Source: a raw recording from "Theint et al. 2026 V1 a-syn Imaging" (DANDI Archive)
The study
Lewy body dementias involve alpha-synuclein aggregates in cortical neurons and impaired visual perception. Thy1-jRGECO1a mice were injected in primary visual cortex (V1) with alpha-synuclein pre-formed fibrils, which seed aggregates, or a control solution, then imaged awake through a cranial window over the following months. The collection was made to ask how this pathology affects spontaneous and visually evoked activity.

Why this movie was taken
It is one of many recordings, not selected for its content, and may be uneventful. An awake, head-fixed mouse faces a black screen 6 months after injection; which injection it got is not stated. Two-photon imaging of upper-layer V1. jRGECO1a brightens in neurons and their processes when they fire; it does not report aggregates. Left: fluorescence, fixed contrast. Right: dF/F of the same field against each pixel's 30th percentile, black 0% to white +60%; faint flickering grain is photon noise. Pixels 1.1 µm. Recorded at 10 Hz, 4 raw frames averaged (0.4 s per frame); 150 frames, 0 to 59.6 s, excerpted from a longer recording (raw frames 240-839 of 3000). Rigidly aligned and smoothed; motion in depth remains and bleaching is uncorrected. The view may be rotated or mirrored.

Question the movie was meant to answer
What spontaneous activity, if any, occurs in this field without a visual stimulus, and where and when?

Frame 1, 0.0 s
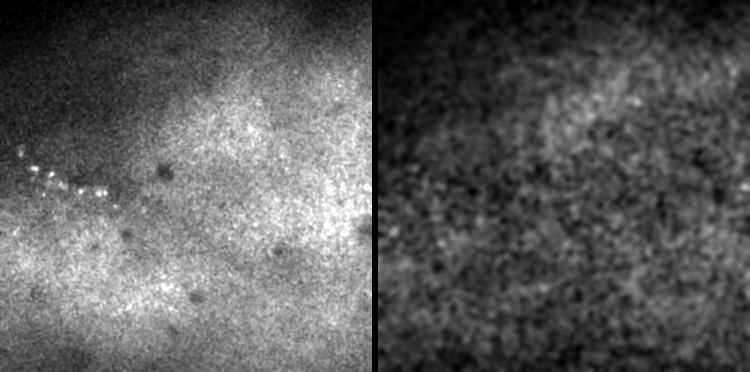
Neurons in this patch of upper-layer V1 express jRGECO1a, a calcium sensor that brightens when spikes or synaptic drive let calcium into cell bodies, dendrites and axons. In Thy1 lines the sensor is carried mainly by excitatory pyramidal cells, so the continuous glow is probably neuropil: tightly packed dendrites and axons, many from cells outside this plane. Few cell bodies stand out, which suggests a superficial plane. The small round gaps are probably unlabelled cells or vessels in cross-section, and the broad dim region may lie under a surface vessel or leave the labelled tissue. The beaded row of bright puncta along its margin could be autofluorescent perivascular cells, strongly labelled processes, or jRGECO1a stored in lysosomes, which is known in these lines (PMC6181368); the sensor cannot identify them as alpha-synuclein aggregates.

Even facing a black screen, awake V1 is normally driven by recurrent cortical input, locomotion and arousal. The recording asks how much of this activity occurs here and whether it is local or shared; seeded aggregates could alter it, but this mouse's injection is unknown.

At this moment the neuropil is raised rather than at rest, about 16% above reference in most labelled tissue and about 27% in the band beside the dim region. The dim region is raised too, although the dF/F view plays down dim tissue. Shared activity could do this, but with bleaching uncorrected part of an early elevation may be signal not yet lost. The few brighter specks cannot be called firing from one frame.

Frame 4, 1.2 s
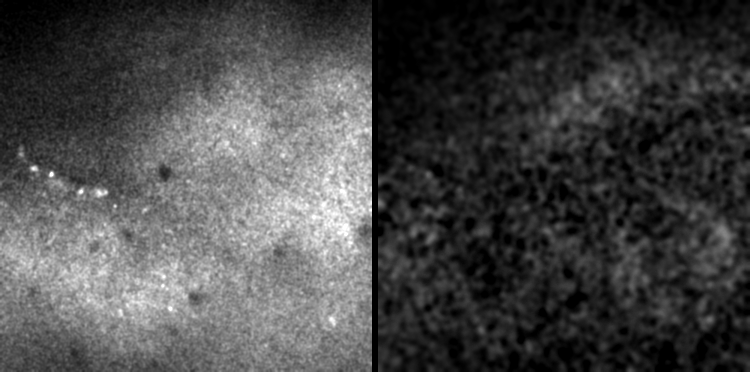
The neuropil sinks together toward its resting calcium level. At 0.0 s the near and far neuropil stood about 16% above reference; both were slightly higher at 0.4 s and fell to about 7% by 1.2 s, leaving a faint patch in the neuropil on the side away from the dim region. Such a fall could be the tail of a small shared event, as dendrites and axons pump out calcium once their common input wanes. In V1 of anaesthetised Thy1-jRGECO1a mice the cell-body signal halves within about 110 to 180 ms (PMC6181368), so a decline spread over 0.8 s would mean that the input faded gradually. No cell body or process flares convincingly.

A small shift in depth remains an alternative, because the tissue dims as a sheet, but the gaps keep their contrast and give it no clear support. The band beside the dim region falls in parallel, from about 27% to 14%, so it probably shares the change even though its level stays higher throughout.

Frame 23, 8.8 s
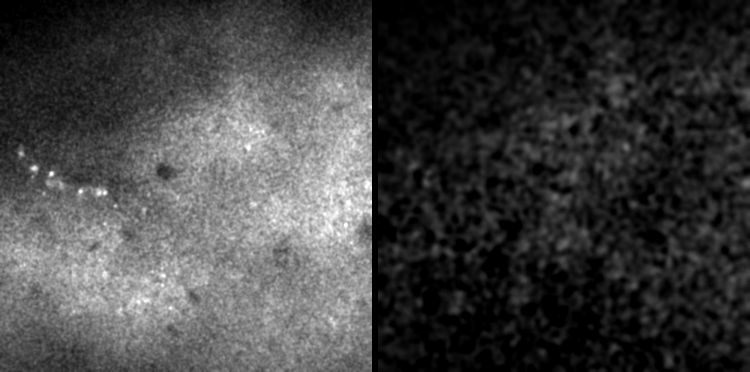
The neuropil shows two weak, shared rises of similar size, one from 2.8 to 4.0 s and one at 6.4 to 6.8 s. Each lifts near and far tissue to about 10 to 14% above reference and then drops back, the second to 2 to 5% in one 0.4 s frame at 7.2 s. No cell body flares. If these rises are neural, they are probably small, synchronous inputs to many dendrites and axons, of the kind arousal or recurrent cortical drive produces in awake V1, rather than strong firing by a few local neurons. The fast fall is compatible with the sensor in Thy1 mice.

Two puncta do flare alone. One between the near and far neuropil reaches about 56% at 2.8 s over surroundings at 18%, is still 32% at 3.2 s and fades by 3.6 s. Another, in the far neuropil near the dim region, reaches about 33% at 8.4 s over 4% and is weaker at 8.8 s. A fast rise with a short tail fits boutons or dendrites admitting calcium, though passage through focus cannot be excluded. The band beside the dim region stays at about 9 to 20% while also following the shared rises, so a slow offset, perhaps focus or vessel shadow, probably lies under the same signal.

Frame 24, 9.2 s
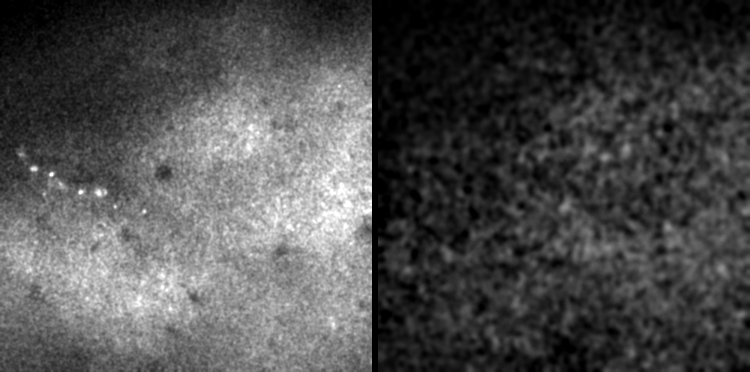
The labelled neuropil brightens together within one 0.4 s frame, a further weak, shared rise. dF/F climbs from about 3 to 10% in the near neuropil and from about 6 to 12% in the far neuropil, with almost no change in the dim region. No cell body or dendrite stands out, though the far punctum that flared at 8.4 s is still raised. If neural, the rise probably reflects calcium entering many dendrites and axons through common input, with an onset fast enough for jRGECO1a, rather than a few local cells firing hard.

The tissue also slips sideways by about 0.7 µm in this frame, so the brain does move a little, which could alter individual puncta. Gap contrast shows no change in focus that would explain the brightening of the whole sheet, which modestly favours activity. A body movement could cause both, by displacing the brain and raising arousal, but behaviour is not shown.

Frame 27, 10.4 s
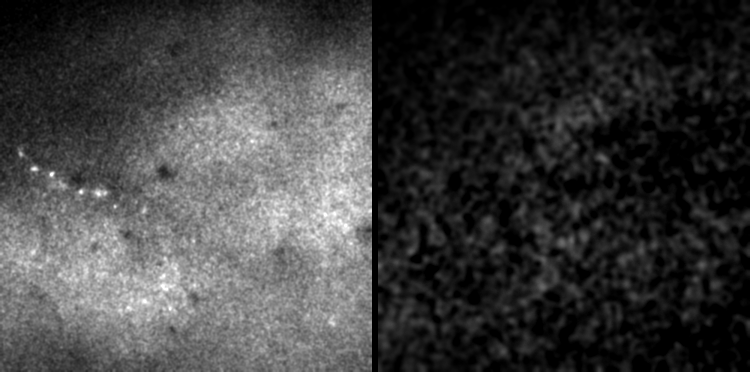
The neuropil's shared rise ends within about a second. From about 12% at 9.2 s, the far neuropil falls through 7 and 3% to about 1% by 10.4 s, while the near neuropil loses less. Dendrites and axons clearing calcium after a brief common input would fit; because the sensor itself decays faster than this in Thy1 mice, the input probably tapered off. No cell body or dendrite flares on its own.

The tissue does not fall uniformly, however. The band beside the dim region holds at about 15% until 10.0 s and then halves, and the dim region itself brightens from about 10 to 18% at 10.0 s before returning. This margin therefore changes with the dim region rather than with the far neuropil, as a vessel shadow, out-of-focus tissue or a small tilt might produce. The brain slips back sideways by about 0.6 µm at 9.6 s, but the larger falls in the far neuropil continue afterwards without a detectable change of focus. The shared part of the rise may therefore still be activity.

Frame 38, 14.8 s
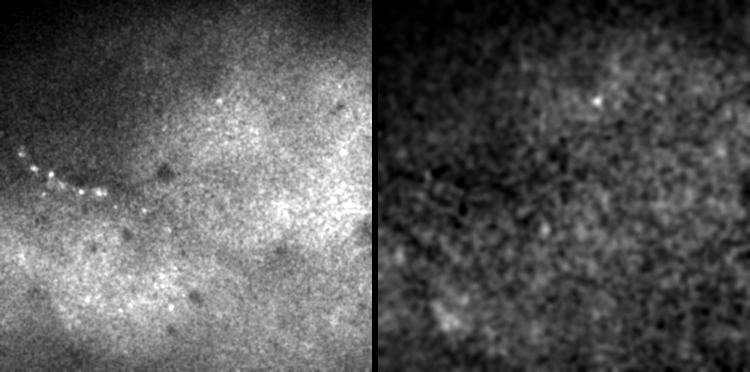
The labelled neuropil rises together at 14.8 s, the strongest shared elevation since the opening second. A weaker rise at 12.4 to 12.8 s had gone by 13.2 s in the far neuropil; that fast a fall is compatible with jRGECO1a in Thy1 mice. From 13.6 s the near neuropil climbs first, to about 10% at 14.4 s, and at 14.8 s near and far tissue both reach about 16 to 18%. The dim region rises in proportion, from about 14 to 20%, although the dF/F view makes it look weak. If neural, this is probably common input, perhaps linked to arousal, reaching many dendrites and axons at once; a rise that includes the dim region could also contain a brightness change not caused by calcium.

A punctum in the far neuropil near the dim region and a small patch in the near neuropil brighten most, and a punctum at the outer end of the near neuropil begins to rise. They could be active boutons or dendrites. The tissue moves sideways by less than 0.2 µm and the gaps keep their contrast, so this frame gives little sign that the plane has moved.

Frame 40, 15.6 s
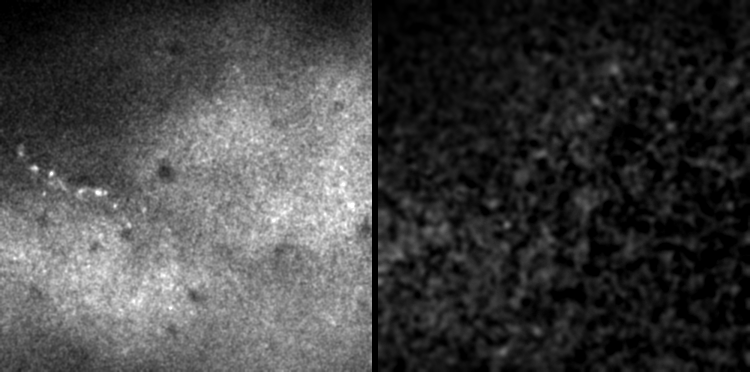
The shared rise collapses within 0.8 s, first in the far neuropil and then in the near neuropil. The far neuropil drops from about 18 to 11% at 15.2 s and 3% at 15.6 s, while the near neuropil stays at about 16% at 15.2 s before halving. This decay is compatible with jRGECO1a in Thy1 mice. A single shared input would not readily explain the staggered fall, so the near neuropil may have kept receiving its own input for one more frame, although a slight tilt could also separate the two areas.

One punctum at the outer end of the near neuropil supports local calcium entry. It climbs with the shared rise to about 43% at 15.2 s over surroundings at 25%, and is still 24% over 13% at 15.6 s. The far punctum that was brightest at 14.8 s drops sharply by 15.2 s, and the near patch fades over 0.8 s; both falls are possible for the sensor. A pair of puncta in the far neuropil stands out only at 15.2 s. Passage through focus remains possible for each, but the gaps show no clear change of plane across the fall. No cell body fires convincingly.

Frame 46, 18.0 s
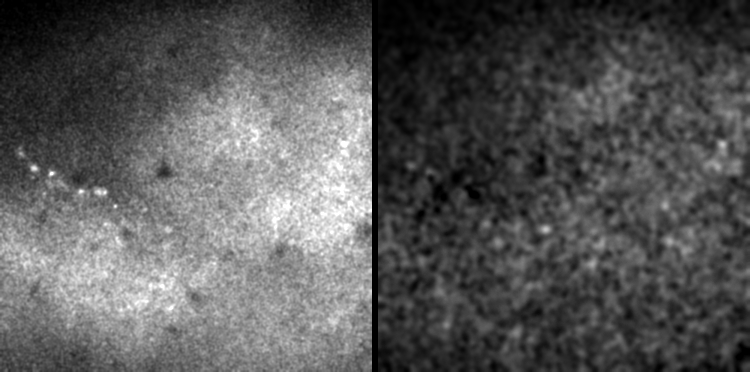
The labelled neuropil climbs slowly from near its resting reference at 16.0 to 16.4 s to about 6% by 17.6 s, then jumps within one frame at 18.0 s to about 14% in the near and 18% in the far neuropil. The dim region shares the jump in full proportion, reaching about 23% from 15%, although the dF/F view plays it down. Common input to many dendrites and axons could do this, but a change reaching even the dim region may be partly something other than calcium. The brain slips sideways by about 0.8 µm in the same frame, which can produce the dark edges along the row; no change of focus is evident.

Beforehand, one punctum in the near neuropil flares at 17.2 s while its surroundings stay quiet. It reaches about 48% over surroundings at 8%, is 20% at 17.6 s and merges into the shared rise by 18.0 s. A sharp rise with a quick tail suits calcium entry into a bouton or dendrite in Thy1-jRGECO1a mice, so this is a good local candidate, with focus still the alternative. At 16.4 s the band beside the dim region is raised by itself.

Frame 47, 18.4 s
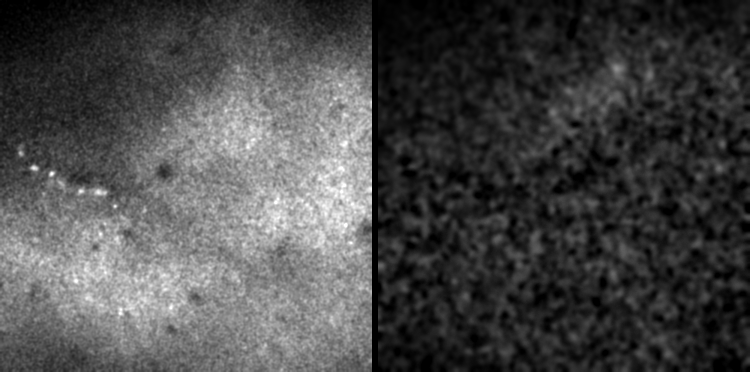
The neuropil's shared jump lasts a single frame. By 18.4 s dF/F has fallen to about 7 to 8% on both sides of the beaded row, roughly its level just before the jump. Dendrites and axons that took up calcium through a brief common input could clear it this fast: cell-body signals in Thy1-jRGECO1a mice halve in about 110 to 180 ms (PMC6181368), so little would remain after 0.4 s. The speed of the fall therefore does not argue against activity.

The tissue structure does not point to movement either. Between 18.0 and 18.4 s the sideways position changes by only about 0.1 µm and no change of focus is evident, yet the brightness halves. One punctum toward the outer edge of the far neuropil keeps its local contrast through the fall, as an independently active bouton or dendrite might. The band beside the dim region and the dim region itself stay raised, at about 14 and 19%, while the neuropil drops, so a separate change in shadow or out-of-focus light there is likely. No cell body or dendrite fires convincingly.

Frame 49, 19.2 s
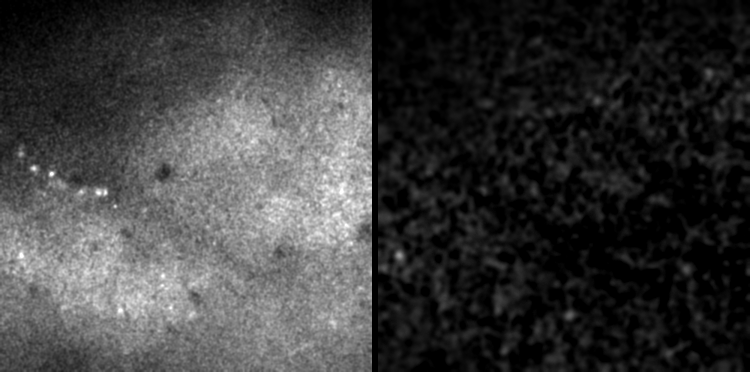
The labelled neuropil rises again at 18.8 s, to about 16% in the near and 13% in the far neuropil, then falls by 19.2 s to about 4 and 1%. With the rise at 18.0 s, calcium signal appears to go up, down, up and down in successive 0.4 s frames. Dendrites and axons driven by two brief bursts of common input could do this, since the sensor in Thy1 mice can largely reset between frames. Brain displacement is a partial rival: the tissue slips sideways by about 0.7 µm at 18.8 s and 0.4 µm back, with no evident change of focus. Breathing or body movement might accompany either; neither is recorded.

One punctum toward the outer edge of the far neuropil flares to about 46% at 18.8 s, after a first peak at 18.0 s, and is gone by 19.2 s, when a punctum at the outer end of the near neuropil, already active at 14.8 to 15.6 s, flares instead. Return to a fixed site suits a bouton or dendrite, though it could also re-enter focus. The band and the dim region, which had stayed raised at 18.4 s, now fall with the rest. No cell body fires convincingly.

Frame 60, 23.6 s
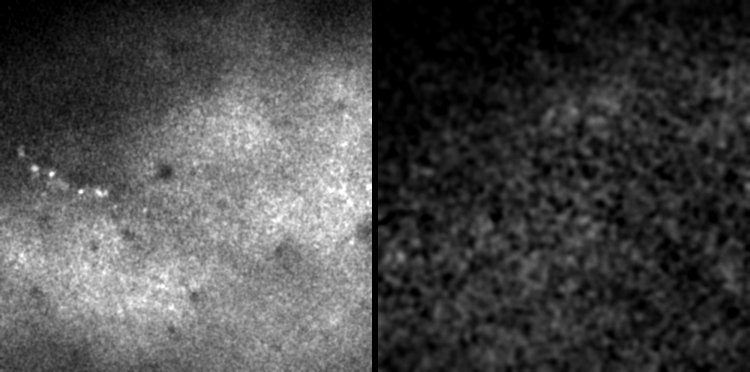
The labelled neuropil stays near its resting calcium level for about four seconds, apart from a weak rise at 22.0 to 22.4 s that is strongest in the near neuropil and gone by 22.8 s, then brightens together at 23.6 s to about 11% near and 8% far. Common recurrent or arousal-related input, admitting a little calcium into many dendrites and axons, could produce it. Brain displacement is possible, but the gaps keep their contrast and do not show it.

Individual processes are more active than the sheet. A punctum at the far neuropil's outer edge flares to about 38% at 20.0 s and tails through 16 and 13% by 20.8 s, as calcium leaving a bouton or dendrite would. During the 22.0 to 22.4 s rise two near-neuropil puncta exceed their surroundings: one reaches about 50% after 27% in the frame before, and the other, at the site active at 19.2 s, about 43%. Both are largely gone by 22.8 s, which the sensor allows. The band beside the dim region rises slightly before the rest at 21.6 s and more clearly at 23.2 s, so it keeps a partly independent component.

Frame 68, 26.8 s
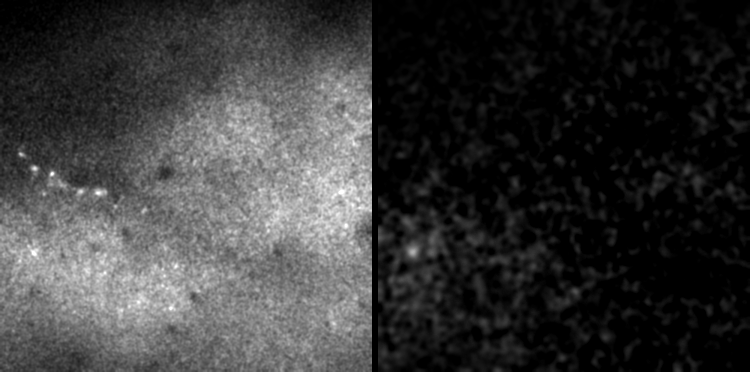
The shared rise lasts longer than the one-frame rises near 18 s, and its location changes. At 24.0 s the neuropil beside the dim region is highest, at about 15%, with the near neuropil at 11%. By 24.8 s the near neuropil has dropped to about 5%, and by 25.2 to 25.6 s the remaining elevation, about 9%, lies mainly in neuropil farthest from the dim region. Dendrites and axons sharing one input should fade together where they lit up, so separate or travelling inputs are possible; a slow tilt of the brain could also shift the balance, and these frames do not decide.

Two puncta give sharper local signals. One between the near and far neuropil flares alone at 26.0 s, to about 27% over surroundings at 5%, and is nearly gone at 26.4 s. By 26.8 s the far neuropil falls to its resting reference while the near neuropil rises to about 5% with a punctum at 36%. Either may be a bouton or dendrite admitting calcium, or may have entered focus; persistence of the second would be a test. No cell body fires convincingly.

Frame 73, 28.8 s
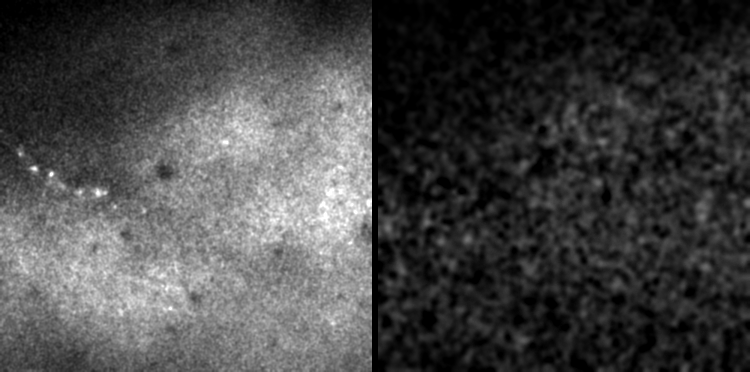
The neuropil falls by 27.6 s to about 4 to 5% below its resting reference, its lowest level so far, then rises in two steps. The band beside the dim region lifts at 28.0 to 28.4 s together with the dim region and slightly with the beaded row, and at 28.8 s the rise spreads within one frame through the near and far neuropil, to about 7 to 9%, while the dim region starts to fall. A travelling wave of input to dendrites and axons is one explanation for the second step. The first step reaches dim tissue and the row, so a changing shadow, out-of-focus light or slight brain movement there is more likely than a distinct neural input.

The near-neuropil punctum from 26.8 s passes the persistence test. It falls from about 36% to 14% at 27.2 s over surroundings at 2%, and to 5% at 27.6 s, which suits calcium leaving a bouton or dendrite rather than a single-frame passage through focus. At 28.8 s a punctum in the far neuropil begins to rise above the sheet. No cell body fires convincingly.

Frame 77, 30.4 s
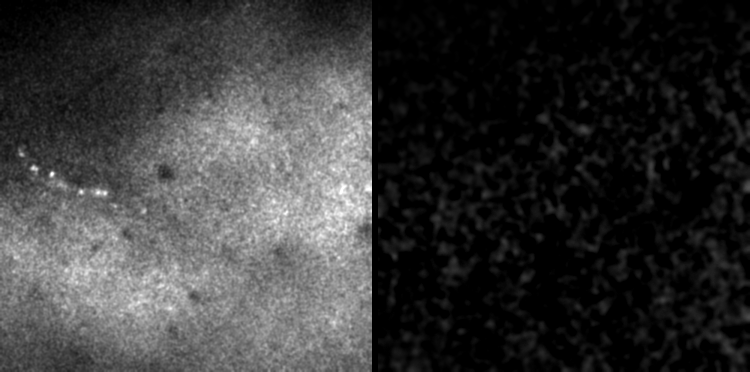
The labelled neuropil reaches a stronger shared rise at 29.2 s, about 13 to 15%, then falls through 7 to 11% at 29.6 s and 1 to 5% at 30.0 s to its resting reference almost everywhere by 30.4 s. Counting the build-up at 28.8 s, this is more graded than the one-frame rises near 18 s. Dendrites and axons taking up calcium through common input that waxes and wanes over about a second would fit, so a neural component is plausible here. The dim region hardly joins, unlike at 14.8 and 18.0 s.

The finer structure supports this. At 29.2 s three widely separated puncta peak together at about 43 to 48%, two in the far neuropil and one in the near neuropil. They are still about 19 to 21% at 29.6 s, above surroundings at 8 to 15%, and are gone by 30.0 s, the short tail expected of boutons or dendrites. The brain slips sideways by about 0.8 µm at 29.2 s, so a joint passage through focus is possible, but the neuropil was already rising. The fall is uneven: by 29.6 s the band beside the dim region has dropped to about 8%, while the far neuropil holds at 11%. No cell body fires convincingly.

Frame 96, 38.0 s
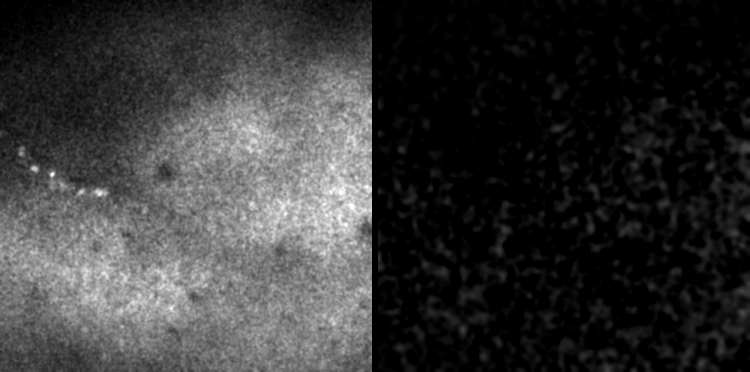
The near neuropil rises twice, to about 10% at 31.6 s and 9% at 32.8 s, with a dip between, and has largely faded by 34.4 s. Dendrites and axons there may have shared an input. At 31.6 s the far neuropil joins weakly, but at 32.8 s it has largely dropped out, so the near tissue either receives its own input or is affected by a slight tilt. A weaker rise peaks at 36.4 s, again mostly near the row, and is gone by 37.2 s.

The better candidate for local activity is a short, curved process in the far neuropil near the dim region, at the site of the 8.4 s flare. It brightens briefly at 33.2 s and again at 35.6 s, when it reaches about 32% while its surroundings stay at rest; it then falls through 21, 17 and 13% and is lost by 37.2 s. A dendrite or axon admitting calcium would do this, and the tail is longer than the sensor's own decay, so entry probably continued. A second far punctum flares to about 27% at 37.2 s, is 13% at 37.6 s and gone at 38.0 s. Either could still have entered focus. Other isolated puncta at 32.8 and 34.4 s are brief, and no cell body fires convincingly.

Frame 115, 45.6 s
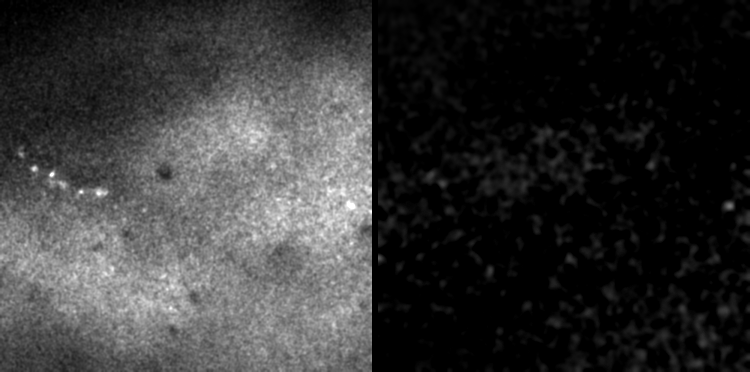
Local calcium entry is clearest in this stretch, at four puncta. The process in the far neuropil near the dim region rises at 38.8 s, peaks at about 56% at 39.2 s and falls to 13% by 40.0 s, with a second, weaker lift to 25% at 40.4 s. A punctum at the far neuropil's outer edge peaks one frame later, at about 49% at 39.6 s, stays at 23 to 33% through 40.8 s and is gone by 41.6 s; it returns briefly at 45.6 s. A near-neuropil punctum flares to about 33% at 43.2 s and 14% at 43.6 s, then vanishes. Another, in the far corner of the field, reaches about 31% at 44.4 s, then 27, 16 and 7%. Boutons or dendrites in cross-section would rise sharply and tail off like this, and their separate timing argues against one shift of focus, though it does not exclude focus for each. Tails beyond a second outlast the sensor, so calcium entry probably continued or repeated.

The shared rise is brief by comparison. At 39.2 s the neuropil reaches about 5 to 6%, and 11% in the band, but most of this is gone by 39.6 s; a weaker lift follows at 40.4 s and the neuropil is below reference by 41.2 s. No cell body fires convincingly.

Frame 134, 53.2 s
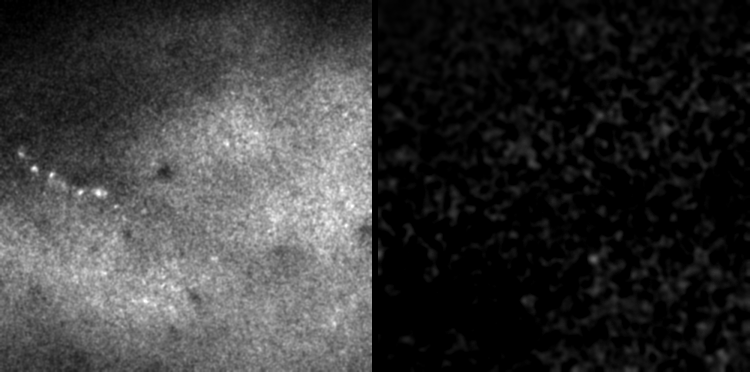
The labelled neuropil rises and falls twice, unevenly each time. At 47.6 to 48.4 s the far neuropil reaches about 5 to 8% and the near neuropil 4 to 6%, while the tissue between them and the band beside the dim region rise less. The near neuropil holds longest, and by 50.0 s everything is at its lowest, about 8 to 10% below reference. At 52.0 s the near neuropil leads a second rise, which becomes shared at 52.4 s and is strongest in the band, then fades by 53.2 s. Separate inputs to dendrites and axons could redistribute calcium this way; slight tilt of the brain is the rival, and neither is directly shown. The falling floor probably reflects slow loss of signal by bleaching or drift rather than quieter neurons.

The punctum in the far corner that flared at 44.4 s fires again in the same place. It reaches about 33% at 48.0 and 48.4 s, then falls through 15 and 7% to 3% by 49.6 s. Two similar transients 3.6 s apart, each with a tail, make it a strong candidate for repeated calcium entry into one bouton or dendrite. The outer-edge punctum from 39.6 s reappears only faintly at 50.8 s. No cell body fires convincingly.

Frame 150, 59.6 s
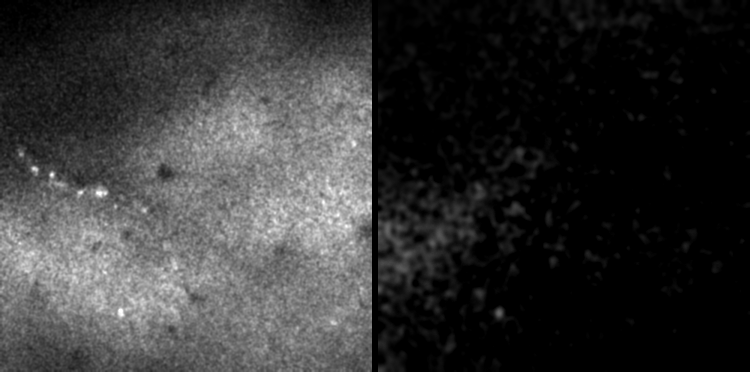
The neuropil ends the excerpt with small, brief rises and no strong network event. The far neuropil lifts at 54.8 s and falls by 55.2 s; the near neuropil leads at 56.0 s, the far neuropil and band follow at 56.4 s, and everything is below reference by 56.8 to 57.6 s. A weak return at 58.4 to 58.8 s has gone by 59.2 s. Common or successive local inputs to dendrites and axons could do this. By 59.6 s the near neuropil beside the row rises alone while the far neuropil is about 7% below reference; local input or a slight tilt could separate them.

Puncta in the far neuropil at 56.4 s are lost by 57.6 s. A near-neuropil punctum flares at 59.6 s at a site that was bright at 22.4 s, but with no later frame its decay cannot be tested.

Over the minute, no cell body fires convincingly. The labelled neuropil also dims slowly, by about 12%, and the band by about 21%, so late frames sit below reference through bleaching or drift and need not mean less firing. The fast rises show no matching change of focus, so weak shared activity is plausible though unproven, and several puncta behave like active processes. This cannot indicate whether the mouse received fibrils.

